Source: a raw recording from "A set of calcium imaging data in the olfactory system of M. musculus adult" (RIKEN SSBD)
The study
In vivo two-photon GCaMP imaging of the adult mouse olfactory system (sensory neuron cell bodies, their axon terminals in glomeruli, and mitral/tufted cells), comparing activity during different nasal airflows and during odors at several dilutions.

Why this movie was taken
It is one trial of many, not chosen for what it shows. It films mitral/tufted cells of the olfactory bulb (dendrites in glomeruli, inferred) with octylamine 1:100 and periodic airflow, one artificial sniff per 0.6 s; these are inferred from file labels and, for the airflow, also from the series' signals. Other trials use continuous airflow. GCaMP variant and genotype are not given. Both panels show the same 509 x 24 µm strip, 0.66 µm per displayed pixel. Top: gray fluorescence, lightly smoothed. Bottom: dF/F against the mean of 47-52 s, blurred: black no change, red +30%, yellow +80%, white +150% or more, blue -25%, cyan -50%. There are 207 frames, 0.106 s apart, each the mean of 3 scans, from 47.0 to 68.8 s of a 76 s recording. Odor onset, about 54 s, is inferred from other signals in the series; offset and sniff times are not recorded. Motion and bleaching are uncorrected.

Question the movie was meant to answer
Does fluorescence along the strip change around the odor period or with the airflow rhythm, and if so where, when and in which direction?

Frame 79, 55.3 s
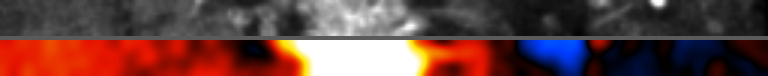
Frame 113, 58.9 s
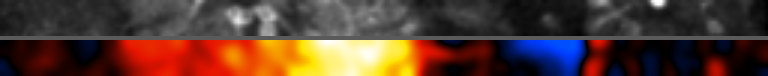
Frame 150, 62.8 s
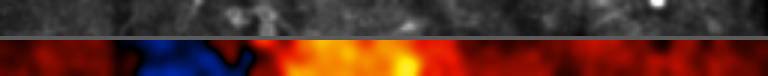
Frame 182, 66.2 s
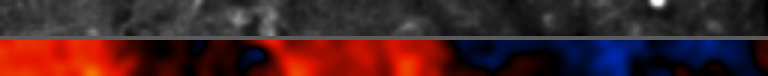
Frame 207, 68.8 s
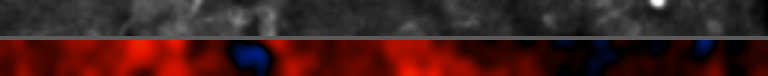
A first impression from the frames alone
The rebound has a different spatial footprint from the odor response at similar strength. Seen: late in the odor (59.4-60.7 s), with the patch near +80% or more, the loop-side flank is at about +50% and the arched processes past the far edge at about +30%. In the rebound (61.9-63.7 s) the patch is again near +70-100%, but the flank and the more distant arches are near baseline. The hottest spots move from the patch centre to its upper part and to the oblique process at its far edge. Inference: the odor recruits the patch plus neighbouring cells or processes, while the rebound stays within part of one glomerulus. It may therefore engage a different cell class or input, not a replay of the odor drive. The notes treat the patch as one unit.

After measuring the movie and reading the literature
After odor, one glomerulus-edge spot stays extra bright
In 3 of 3 trials where this smell-processing unit lit up again after the odor, the unit's centre lit up in roughly its odor pattern, but one spot about the size of a cell on its edge became too bright for the unit's level; whether that is extra input or slower signal decay is untested.

Two tests that would settle the cause, cell identity by sparse labelling and a separate measure of synaptic drive, cannot be run on these files. One that could be run went against my first reading: the spot described below does not follow each sniff more strongly in the rebound.

After the odor the slow mid-strip glomerulus falls to about +33%, then returns to about +67%. The reader proposed that this rebound has a different footprint from the odor response. That holds for one spot.

The flank drops from +64% to +2%. But in 4 of 4 movies it does not follow this glomerulus during the odor and stops with it, like the left glomerulus. Its loss says nothing about the rebound. The arches as a region are not weaker in the rebound at matched patch level in 3 of 3 comparisons by more than 0.01, though a narrow part is weaker in the two periodic trials. There is no upward shift. Core maps of odor and rebound correlate at 0.80-0.95, against 0.86-0.90 for two odor epochs. The rebound therefore covers the visible core in roughly the odor pattern; a small core change remains possible.

The exception is the oblique process at the far edge, near 15 µm across after smoothing. Relative to the patch it rises in 3 of 3 rebound trials, from 0.71, 0.93 and 0.70 to 1.33, 1.34 and 1.44. The largest change is at the same pixel each time and survives surround subtraction. The excess begins after odor offset but before the rebound, grows with it and fades slowly; Oca_22, without a rebound, has a weaker one. During odor the ratio was steady in only 2 of 4 trials, rising in Oca_23 and falling in Oca_22.

What is seen, then, is a slow added signal at one spot. A cell or dendrite of the same glomerulus with extra or released drive is an inference. Simple slow clearance underpredicts the rebound in 3 of 3, but nonlinear clearance, or an overlapping process from another unit, remains open, and Oca_21's increment is no larger in the spot than in the patch.

Processing: three-scan averages, a single 24 µm strip, display smoothing, gamma and an unsubtracted detector offset could distort sizes and dF/F. I used absolute dF and the same pixels at both times, so these should not create a time-dependent ratio at one locus; in-plane shifts are at most 0.15 native pixel, while axial motion is untested.

PMC3578271 reports offset-responding cells around glomeruli and PMC6597857 diverse sister tufted cells. This is one further case, in one spot of one field.

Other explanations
1. Slow calcium clearance or indicator nonlinearity in a cell-like compartment (30%). For: excess is slow, starts at offset, occurs weakly without a rebound, and leaves the sniff-frequency slope unchanged. Against: the simple model underpredicts 3 of 3 rebounds; fitted to all data, it still leaves +21 to +88, with time constants 0.8-8 s. A nonlinear model was not tested.
2. Inhibition of the spot during odor, released at offset: included in the 45%, not separable here. The adjacent dark zone is -31 to -44 in odor in main.
3. Overlapping process of another unit (20%). For: extra slow level without extra sniff-frequency slope. Against: same onset as the patch, and surround subtraction keeps the effect. Not excluded.
4. Motion, focus, averaging or display (5%). Shifts are small and the locus repeats; axial motion cannot be tested in one plane.
5. Rebound confined to part of the glomerulus: not supported (core maps).

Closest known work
Nearest opened: PMC3578271 (passages). Juxtaglomerular cells cluster around a parent glomerulus; 3% of responding cells and 2% of glomerular regions are OFF. Same: offset-linked activity at a glomerulus. Differs: OFF cells there respond at offset; this spot responds from onset and gains a slow excess after offset. What is left as new is only that comparison of one spot with its own glomerulus across odor and rebound.
PMC6597857 (passages): sister tufted cells differ in inhalation-linked timing; single inhalations, not a post-odor rebound in the passages read.
PMC5890244 (passages): sister M/T cells respond diversely; spikes, no spatial map.
PMC8059884 (passages): some glomerular glutamate signals return slowly after offset, and glutamate matches M/T calcium closely.
PMC6397952 (passages): some M/T cells respond to concentration decrements; no imaging footprint.
PMC6265328 (abstract only): functional microdomains in glomeruli rare in OMP+/- mice; presynaptic.

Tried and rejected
Gain switch of the spot (my first reading): rejected, because the sniff-frequency slope does not rise in any of the 3 rebound trials; it does rise in Oca_22 (0.74 to 1.23), where the late signal is small. Exact replay of the core: weakened. In Oca_21 odor-rebound r (0.80) is below odor-odor (0.86), and core difference maps agree between two trial pairs (0.48, 0.48, -0.01), so a small core change is possible; split-half is 0.97-0.99 over the wider core. A steady odor ratio in all trials: false in 2 of 4. Arches silent, upper shift, partial-glomerulus rebound: not supported. Excess unique to rebound trials: rejected (Oca_22). The first draft mislabelled Oca_21 as Oca_22 once; corrected. Bright fixed blob changed by at most +6% (main, odor). A check failed at the motion step, rerun; a check was empty.

